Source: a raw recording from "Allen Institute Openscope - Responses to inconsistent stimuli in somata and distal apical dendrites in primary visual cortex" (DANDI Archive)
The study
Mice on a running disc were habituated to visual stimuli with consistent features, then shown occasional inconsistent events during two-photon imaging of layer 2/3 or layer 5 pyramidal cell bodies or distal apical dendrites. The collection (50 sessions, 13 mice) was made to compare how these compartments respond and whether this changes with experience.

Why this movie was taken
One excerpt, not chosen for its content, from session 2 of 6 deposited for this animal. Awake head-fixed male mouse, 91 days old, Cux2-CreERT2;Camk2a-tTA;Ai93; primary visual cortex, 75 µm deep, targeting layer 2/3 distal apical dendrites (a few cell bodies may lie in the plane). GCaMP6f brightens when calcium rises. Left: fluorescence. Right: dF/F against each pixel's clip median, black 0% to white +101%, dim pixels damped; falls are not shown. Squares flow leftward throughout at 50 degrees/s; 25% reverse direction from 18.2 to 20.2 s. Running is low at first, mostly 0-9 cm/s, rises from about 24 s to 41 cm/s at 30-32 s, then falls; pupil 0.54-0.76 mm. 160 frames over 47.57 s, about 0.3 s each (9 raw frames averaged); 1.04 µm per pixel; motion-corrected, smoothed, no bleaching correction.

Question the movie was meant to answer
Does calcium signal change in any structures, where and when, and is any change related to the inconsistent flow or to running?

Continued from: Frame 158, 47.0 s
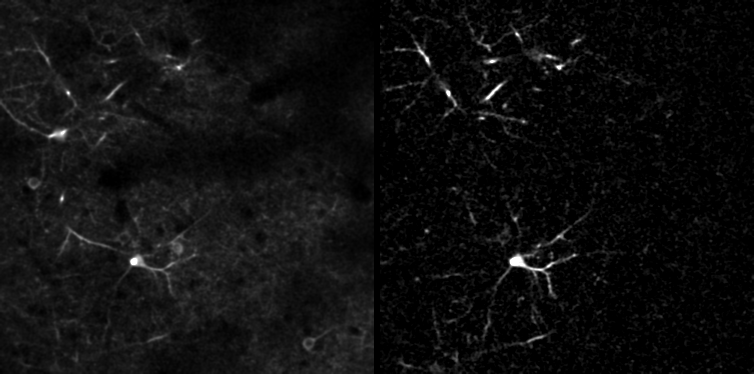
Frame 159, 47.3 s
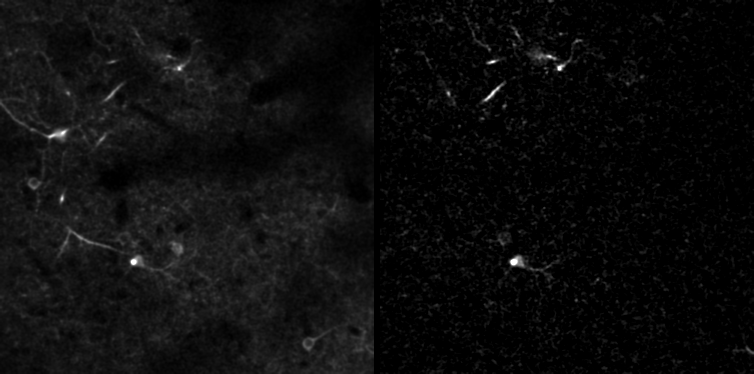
The neurons that fired in this last cluster are clearing calcium from their thin branches while their thickest parts stay loaded, and no new arbor fires. In the compact neuron, the fine branches are near baseline and the forking dendrite remains only faintly, in its old place. One round part stays strongly raised beside a dimmer lobe, repeating the arrangement at 20.9 s. The parts are therefore probably distinct, perhaps a thick trunk crossing the plane beside the soma's cap. The separate soma touching it keeps a faint rise in its cytoplasm.

The oval-bodied arbor keeps only a weak spot and traces, whereas the thick-branched arbor, which fired at 46.1 s and again at 47.0 s, keeps several thick segments raised around its diffuse body. Its wider processes would hold calcium longer, and the second burst is recent. Landmarks hold, so the branch loss is mainly clearance rather than focus.

The excerpt thus shows repeated, cell-by-cell dendritic activity before, during and after the reversal, with no whole-arbor population response to it or to running.

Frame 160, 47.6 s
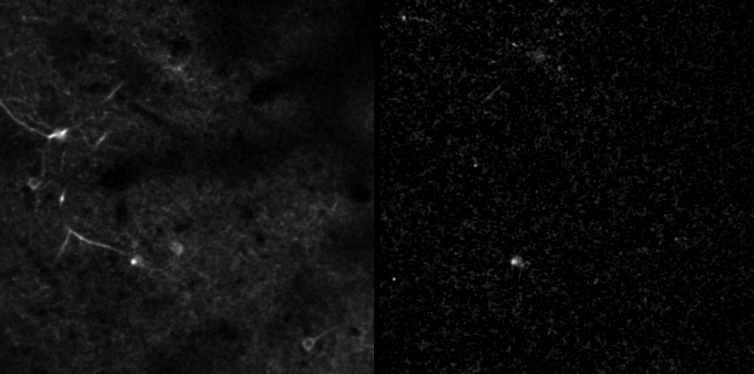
The last cluster of firing is ending, with both still-loaded neurons clearing calcium from their thicker parts too. In the thick-branched arbor, the straight thick process drops from strongly raised to a faint trace in the same place, the bright spot on another process disappears, and only a weak haze marks the body. A fall this fast within about 0.3 s matches its near-complete clearance between 46.4 and 46.7 s, so the signal at 47.0-47.3 s was a separate brief event rather than one slow tail. The forked dendrite and ring-shaped somata hold their layout, so real clearance is likely.

The compact neuron has lost its remaining branch signal, while its body stays moderately raised, again the slowest part to recover. The faint rise in the separate soma beside it has also gone.

A short neurite at a far corner and a few isolated spots are newly raised, but one final frame cannot separate calcium entry from focus or noise. No new arbor fires.

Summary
Layer 2/3 pyramidal neurons load their dendrites with calcium when somatic spikes travel back into them or when dendrites spike locally. Here activity was sparse and passed among a few recurring trees. An oval-bodied arbor loaded at 1.2, 7.2, 12.3, 12.9, 20.6, 36.2, 37.1 and 47.0 s; a thick-branched neighbour at 3.9, 7.8, 12.6, 15.6, 20.0, 27.8, 35.0, 46.1 and 47.0 s; and an arbor beside a ring-shaped soma with a process at 1.2, 5.1-5.4, 15.0-15.3 and 20.9 s. The compact neuron, probably a soma, filled at 15.9, 20.6 and 21.8 s, fired repeatedly from 26.0 to 32.0 s during running, weakly at 37.1 s and again at 47.0 s. A soma touching it loaded with its process at 32.3 s. Most clear events filled many branches together, favouring back-propagating bursts or tuft-wide spikes. Thin branches usually recovered before bodies, as faster extrusion predicts. Axial shifts are clear at 9.9, 16.2 and 25.7-26.0 s. The background also brightened across the field by about a tenth at 18.6-19.1 and 28.4-29.0 s.

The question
The movie answers this partly. Calcium clearly changed in individual dendritic trees and in the compact neuron's body. No link to the inconsistent flow is established. The best candidate is the diffuse rise that began about 0.4 s after the reversal and was the largest of the clip by a narrow margin; landmarks held, so focus does not readily explain it. A similar rise came at 28.7 s without any flow change, and it reached the vessel shadows, so out-of-focus neuropil and stray light cannot be separated. In the same animal's next session the background also rose about a second after a reversal, but the image structure changed there too, and another mouse showed no rise. Four arbors fired at 20.0-20.9 s, straddling the reversal's end, but a short run and pupil widening came then too, three arbors had clustered at 15.0-15.9 s at rest, and the same cells clustered again about 27 s after the reversal. During running the compact neuron and some edge dendrites were more active, while the oval-bodied and thick-branched arbors were not. One reversal and one main running bout cannot separate either influence from chance.

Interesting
1. Different arbors often loaded within about a second of each other (1.2, 12.3-12.9, 15.0-15.9, 20.0-20.9, 37.1 and 46.1-47.0 s). Shared input or brief arousal could align them, but shifting the event times at random gives nearly as many coincidences (52 pairs against 61), so confidence is low. Long recordings aligned to pupil and running would test this.

2. The compact neuron's body often stayed raised after its branches emptied (16.5, 20.9, 47.6 s), and through 26.9-27.8 s while it spiked again. In V1 layer 5 cells somatic calcium signals are also slower than dendritic ones (PMC6974354). Slower clearance from a larger volume is the likeliest cause, with extra somatic spikes that invade branches weakly as an alternative. Fast multi-plane imaging with somatic electrical recording would separate these.

3. The forked process touching the compact neuron, and the bright long-process cell, stayed bright but showed no convincing transient; the largest changes in the bright cell came when the plane shifted. They could be silent cells with high indicator content, or cells with chronically raised calcium, perhaps unhealthy. Their lack of response is moderately certain, its meaning uncertain. A z-stack showing where the process leads and whether indicator fills the nucleus, plus stimulation or lifetime-based calcium imaging, would help.

